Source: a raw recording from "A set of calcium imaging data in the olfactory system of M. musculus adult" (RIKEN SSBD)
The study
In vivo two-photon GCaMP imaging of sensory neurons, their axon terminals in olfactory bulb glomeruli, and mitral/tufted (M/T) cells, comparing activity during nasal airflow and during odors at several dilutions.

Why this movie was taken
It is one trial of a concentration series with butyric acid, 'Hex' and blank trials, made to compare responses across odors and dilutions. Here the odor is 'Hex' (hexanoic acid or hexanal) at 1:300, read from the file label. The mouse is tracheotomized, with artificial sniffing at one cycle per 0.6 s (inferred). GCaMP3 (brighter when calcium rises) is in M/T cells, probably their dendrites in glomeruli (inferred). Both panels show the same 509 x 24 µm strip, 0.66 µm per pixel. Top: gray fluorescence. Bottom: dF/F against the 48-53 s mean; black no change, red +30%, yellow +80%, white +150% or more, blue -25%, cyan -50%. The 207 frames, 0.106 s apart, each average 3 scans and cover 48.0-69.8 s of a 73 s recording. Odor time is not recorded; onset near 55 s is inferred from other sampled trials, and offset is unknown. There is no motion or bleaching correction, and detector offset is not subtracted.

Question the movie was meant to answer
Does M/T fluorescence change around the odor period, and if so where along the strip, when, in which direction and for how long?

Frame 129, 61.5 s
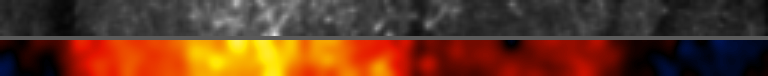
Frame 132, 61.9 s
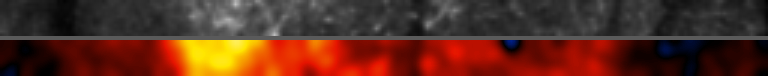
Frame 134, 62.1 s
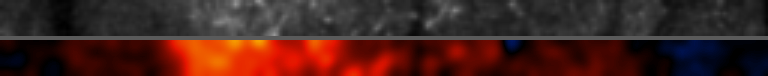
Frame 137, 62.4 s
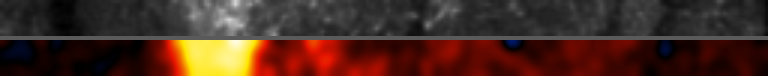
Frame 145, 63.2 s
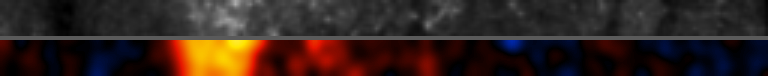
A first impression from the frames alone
One probable glomerulus keeps pulsing with the sniff for at least 8 s after its neighbors fall silent. Seen: from about 61.5 s the flank and neuropil fall to near baseline by 62-64 s. The patch still peaks at about 90-120% at 62.4-63.0 s and about 66-78% at 69.6 s. Its late peaks (62.4, 63.0, 63.6, 64.2, 64.8, 66.6, 69.6 s) fit the pre-odor sniff phase at a period near 0.6 s. A freely decaying after-discharge would not have to keep that phase, so each sniff probably still triggers the burst. Inference: residual odor acting on a very sensitive receptor, odor held in the mucosa, or a circuit that makes this glomerulus respond more strongly to airflow after the odor. The late decline also levels off instead of running smoothly to zero.

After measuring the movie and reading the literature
One smell relay keeps pulsing after odor response
After the main odor response had collapsed in neighboring tissue, one small patch of a mouse's smell center kept flashing once per artificial sniff for about eight seconds in both trials examined with this odor, but whether leftover odor or the brain circuit itself caused it was not tested.

The cause could not be tested: airflow was never stopped, odor was not measured, valve times are absent and sensory axons were not recorded. The one dose test possible went against the simplest cause, as given below.

Seen. Each glomerulus collects input from one receptor type, so a patch of M/T dendrites acting as a unit is probably one glomerulus (established knowledge; identity not proven). In Hex 1:300, 3 of 3 adjoining regions collapse from about 61.3 s, leaving only a small neuropil tail, while the patch stays 100-130% above its own baseline. All 12 whole sniff cycles after 62.3 s exceed the largest pre-odor pulse. The same holds for 12 of 12 in Hex 1:2700, against 0, 0 and 1 of 12 in the blank and two butyric acid trials. Thus 2 of 2 Hex movies, 0 of 3 controls, one mouse. The levelling off does not repeat.

Averaging three scans leaves 5.7 frames per sniff and cannot create these pulses. Clipping is absent late and sniff-locked movement is at most 0.021 pixel in the Hex trials.

The sniff link is shown. On the clock of an unresponsive region the patch moves 51 and 57° early during odor, then returns to between -2 and +12° of its pre-odor phase. The return is less exact against other regions, up to 34° off on the right, and the starting lead differs between trials. A free oscillator is very unlikely, but persistent firing divided up by ongoing airflow would keep the same phase, so the reader's reasoning goes too far there.

Inferred. I prefer residual odor at a very sensitive receptor, about 55%. The patch responds first, the effect is odor-specific, and airflow responses elsewhere do not grow. In both butyric acid trials strongly driven sites are suppressed and then pulse again from about 66 s, which fits washout or rebound equally well. Against it, ninefold dilution left the odor map unchanged (correlation 0.997, slope 1.007) and the after-response no smaller. Saturation, adaptation or a dose not following the label must then be assumed. Persistent or raised-gain circuit activity is the main rival (28%); one of two butyric rebound sites does not return to its pre-odor phase, which speaks against that as a rule.

The record has no paper and none was found. The nearest paper opened, PMC13066794, already reports long odor-specific post-odor activity in M/T glomeruli. PMC8059884 reports glutamate input returning slowly after offset. What remains is a two-trial case, followed sniff by sniff, of nearly odor-sized pulses at near pre-odor timing: a new case of a known kind.

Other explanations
Persistent M/T or glomerular-circuit activity (including raised gain to plain airflow), divided into pulses by airflow input: about 28%. For: phase near the pre-odor airflow phase in 2 of 2 Hex trials; not reduced by ninefold dilution; between-pulse decay 0.43-0.46 s is slower than the neighbors' offset of 0.25-0.35 s, allowing a small tonic floor. Against: the pre-odor lead is not a fixed airflow property (76 and 48° in the Hex trials, about 0° in the blank, against the left), and 1 of 2 butyric rebound sites (r2) does not return to its pre-odor phase: 88 and 67° before, 120 and 140° after. The reader's argument that an after-discharge need not keep sniff phase does not exclude one modulated by airflow.
Sensory neuron after-response, still airflow-gated: about 10%. Not separable without axon recording.
Odor valve still open, or abrupt change to a weak leak: about 4%. 3 of 3 strongly responding neighbors collapse together in both Hex trials, so delivery must have fallen sharply.
Free-running oscillator: about 2%. Frequency matches the clock in 2 of 2 trials (1.674 and 1.668 Hz) and cycle-window phase concentration is at least 0.98.
Motion, focus, clipping, blur, splice, averaging: under 1%. Three-scan averaging gives 0.106 s frames, 5.7 per sniff, so the 0.6 s rhythm is well sampled; averaging can blunt peaks and blur phase but not create pulses in one patch in 2 of 5 movies. The 4 µm blur is in the bottom panel only and cannot make a 48 µm patch; the patch is seen in the gray panel. This is a single optical strip with no projection along depth. Slow axial drift limited to the patch is unlikely, since neighbors return to near baseline.

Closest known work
Nearest opened: PMC13066794 (passages read). Mesoscale two-photon imaging of M/T dendrites in mouse glomeruli; odor-specific activity persists after odor and is decodable for the 50 s interval. Same: M/T glomerular dendrites, long odor-specific post-odor activity. Differs: awake, mainly inverted OFF ensembles. Left as new: one glomerulus-sized patch keeping an excitatory response at nearly odor-sized pulses, followed sniff by sniff with its phase.
PMC8059884 (opened): glutamate onto M/T dendrites includes 'prolonged increases that returned slowly to baseline after odorant offset'; hexanoic acid was among the odors. Differs: different signal; no 8 s sniff-locked case in the passages read.
PMC6597857 (opened): artificial inhalation; mitral excitation outlasting sensory input within one inhalation.
PMC3610170 (opened): GCaMP2 M/T glomeruli; offset can give apparent responses from sniff bursts in awake mice; here the sniff is fixed.
PMC9352350 (opened): Methods mention measures against odorant adsorption and inter-trial contamination.
PMC6397952 (opened): no match for the terms searched.
By title closest but not read: Patterson et al. 2013, PMC3761593 ('persist as an odor afterimage'; full text unavailable) and Matsumoto et al. 2009 ('Odor-induced persistent discharge of mitral cells'; seen in a reference list).

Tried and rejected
- Motion, clipping, duplicate frames and display gamma as causes: rejected.
- General rise in airflow response: rejected; other regions unchanged or lower.
- Shorter or smaller after-response at weaker dose: not found in size; only the late slope agrees, n = 1 each.
- Carry-over between trials: no support from phase (Hex pre 69, 50°; butyric 58, 53°; blank 3°); brightness ratios confounded by display scale and offset.
- Return to pre-odor phase as a general rule for rebounds: fails at r2 in 2 of 2 butyric acid trials, holds at far.
- Levelling off: not repeated.
- Between-pulse decay as a test for a tonic part: does not decide.

